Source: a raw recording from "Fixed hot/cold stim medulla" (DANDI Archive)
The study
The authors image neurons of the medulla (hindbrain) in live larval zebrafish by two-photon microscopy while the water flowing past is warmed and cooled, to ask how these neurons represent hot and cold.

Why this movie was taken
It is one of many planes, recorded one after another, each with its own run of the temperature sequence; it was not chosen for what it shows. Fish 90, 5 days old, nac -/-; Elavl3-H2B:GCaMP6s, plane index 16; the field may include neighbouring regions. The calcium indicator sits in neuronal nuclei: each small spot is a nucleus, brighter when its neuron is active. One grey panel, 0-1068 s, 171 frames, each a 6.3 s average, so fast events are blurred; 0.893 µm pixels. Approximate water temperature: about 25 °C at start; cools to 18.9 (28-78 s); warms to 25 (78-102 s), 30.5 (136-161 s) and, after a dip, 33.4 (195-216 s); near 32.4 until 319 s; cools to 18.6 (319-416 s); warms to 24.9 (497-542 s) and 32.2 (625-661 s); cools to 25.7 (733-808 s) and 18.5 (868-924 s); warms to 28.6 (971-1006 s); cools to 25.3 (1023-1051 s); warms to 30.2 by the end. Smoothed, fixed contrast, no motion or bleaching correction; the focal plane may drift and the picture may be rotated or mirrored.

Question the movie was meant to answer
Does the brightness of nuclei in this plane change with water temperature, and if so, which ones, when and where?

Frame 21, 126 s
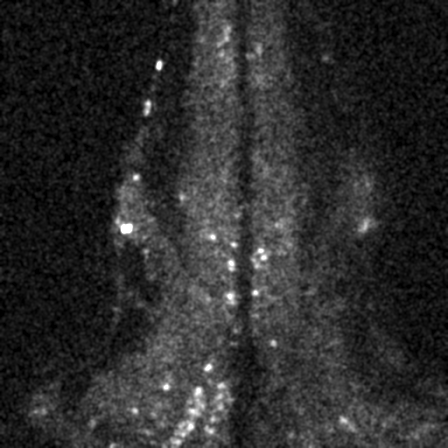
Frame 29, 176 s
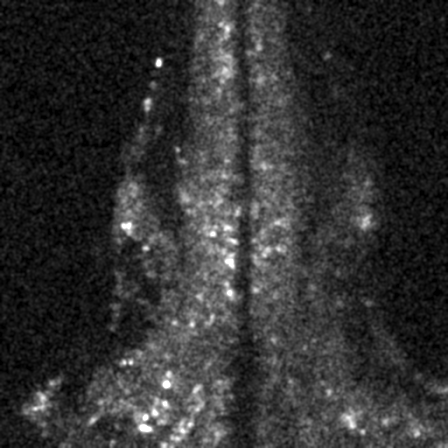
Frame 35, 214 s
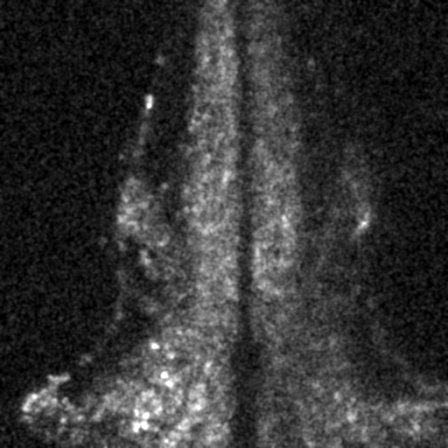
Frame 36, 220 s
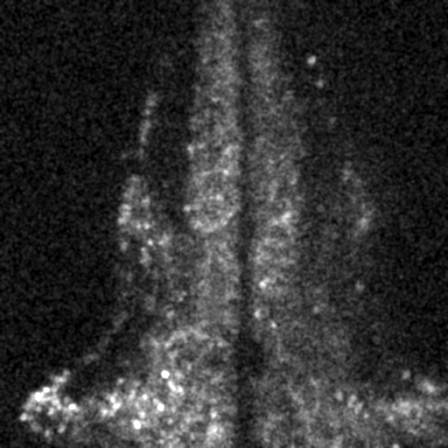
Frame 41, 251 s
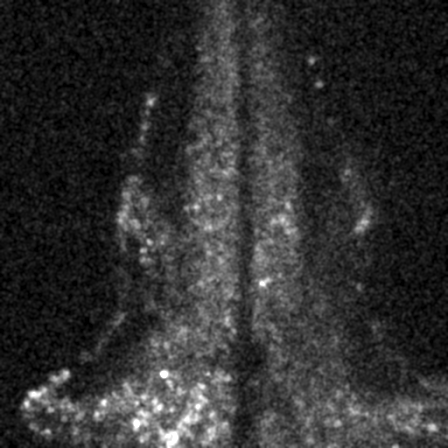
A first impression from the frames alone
Widespread recruitment may be locked to the end of warming, not to a temperature. My notes call this a delayed response to recovery from cold. The timing suggests something more specific. Recruitment begins near 107, 553 and 1012-1018 s. Listed warming ends at 102, 542 and 1006 s, so the lag is about 5-12 s in each case. Measured from warming onset (78, 497, 971 s) the lag varies from about 29 to 56 s. The third episode starts at 28.6 °C, well after the water passed 25 °C, so a 25 °C threshold fits poorly. Paramedian recovery and wide activity at 170-176 s also follow a warming offset (161 s). This could be a warming-off or rate-change signal, release from inhibition during warming, or a swim released when warming stops. Slow nuclear calcium, 6.3 s frames, approximate temperatures and few events all weaken it, and the heating that ended at 661 s produced only a small paramedian response.

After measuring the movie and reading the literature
Recruitment is not locked to warming's end
A group of hindbrain cells in one young zebrafish lights up each of the three times chilled water is rewarmed, but not at a fixed delay after warming stops, and the microscope's focus appears to slip to another depth at about the same moments, so we cannot say how much of it is brain activity.

First, what could not be tested: there is no depth marker, z-stack, tail record or temperature at the fish, so activity and focus cannot be separated here.

The recruitment itself is there. After 3 of 3 rewarmings from cold the same 41 of 274 nuclei brighten; shifting all traces together never gives more than 6. Neighbouring plane 14 of this fish does the same with 39 of 304. Repetition beyond that is weak: three of the other four movies exceed the 95th percentile of their null but not its maximum, and plane 9 shows none.

The lock to the end of warming does not hold. Half-rise lags are 13, 7 and 2 s, and at a low level the rise starts before warming ends in 2 of 3 episodes. A constant lag is found in 0 of 3 further movies timed. Delay from 23-24 °C is steadier at half-rise, but at the lowest level warming start and 21 °C do better, and neither other fish shares one threshold. With three events I do not choose among them. Against my reading, counting all nuclei rather than those selected shows 39-67 rising after the three remaining warming ends too, with about as many falling. So a loose effect of offsets survives; the fixed lag does not.

The focal plane probably moves with the temperature sequence. Main resembles quiet plane 14 when recruitment is present and much less when hot. An index of that resemblance, from lateral tissue with all changing nuclei masked, correlates 0.73 with the recruited nuclei, above any shifted version (0.49). It leads them in 2 of 3 episodes. Places of recruitment already hold contrast in quiet plane 14. Against this as the sole cause: the index is raised at 450-525 and 875-900 s with little recruitment; equal index goes with 5.3 and 8.1 units of recruitment; and frames matched for index are brighter after rewarming than in cooling or cold, though on 3-5 frames each. Published work also holds that cell bodies change little over a few microns, and the shift here is not measured.

Could processing have made it? The 6.3 s averaging, smoothing and slow nuclear calcium blur onsets by more than some differences compared, and approximate temperatures add error; they do not create 41 repeated risers. Single-plane excerpting of a moving brain could create part of them. Contrast is fixed within a movie.

I take the warming-end lock as not real, and the event as a mixture of focal shift and a probable response to recovery from cold. The nearest paper opened (PMC12151342) ties zebrafish swimming to the temperature derivative; no source paper was found.

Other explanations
1. Warming-off, rate-change or release signal at constant lag (the reader's): about 5%. Onset precedes warming end at low level in 2 of 3 episodes; half-rise lags in fish 71 are -4.5, -17.9, -11.9 s and in fish 85 +11.5, -6.3, +14.1 s. A looser, variable-lag form is not excluded, because many nuclei change after all six offsets.
2. Delay after passing about 23-24 °C: about 25% for the real part. Best at half-rise in main (SD 1.3-1.5 s); for plane 14 23 °C gives SD 1.0 s and 24 °C 2.0 s. Against: not best at level 2; thresholds were chosen after seeing the data, on three events; fish 71 half-rises at 24.0, 21.4, 21.9 °C and fish 85 at 24.7, 24.2, 29.0 °C.
3. Time from warming start: about 20%. SD 2.5 s at level 2, 7.2 s at half-rise.
4. Focal shift alone: about 20%; see the evidence against in the explanation.
5. Swims released when warming stops: untestable, no tail data.

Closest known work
Nearest opened: PMC12151342 (passages), larval zebrafish: swim generation depends on the temperature derivative, on increases and on changes in the speed of change. Same: animal, sensitivity to thermal rate. Differs: passages read are on swimming, not on medullary nuclei after cold. PMC7318612 (passages): z-motion changes intensity of regions going in and out of focus; soma are said to change relatively little over a few microns, which speaks against a small shift explaining nuclei here. Differs: mouse synapses, motor movement. PMC10624821 (search opening only): Drosophila thermal ON responses. What would be left as new is only the unseparated rewarming response, not the warming-end lock.

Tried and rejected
Constant lag to warming end: rejected. Saturation: negligible. In-plane drift up to about 5 px: registered before measuring. Chance selection: rejected for main and plane 14 by both nulls, not for plane 9, and only weakly for plane 10 and the other fish. Lateral activity as the source of the index: reduced by masking all changing nuclei, correlation stays 0.73, not excluded. My own earlier statement that the index leads the nuclei at every recruitment: corrected, 2 of 3 once masked. Planes 9 and 10 as depth references: main against plane 10 is 0.06-0.18, uninformative; the printed part of plane 9 is similar and its table was cut off.

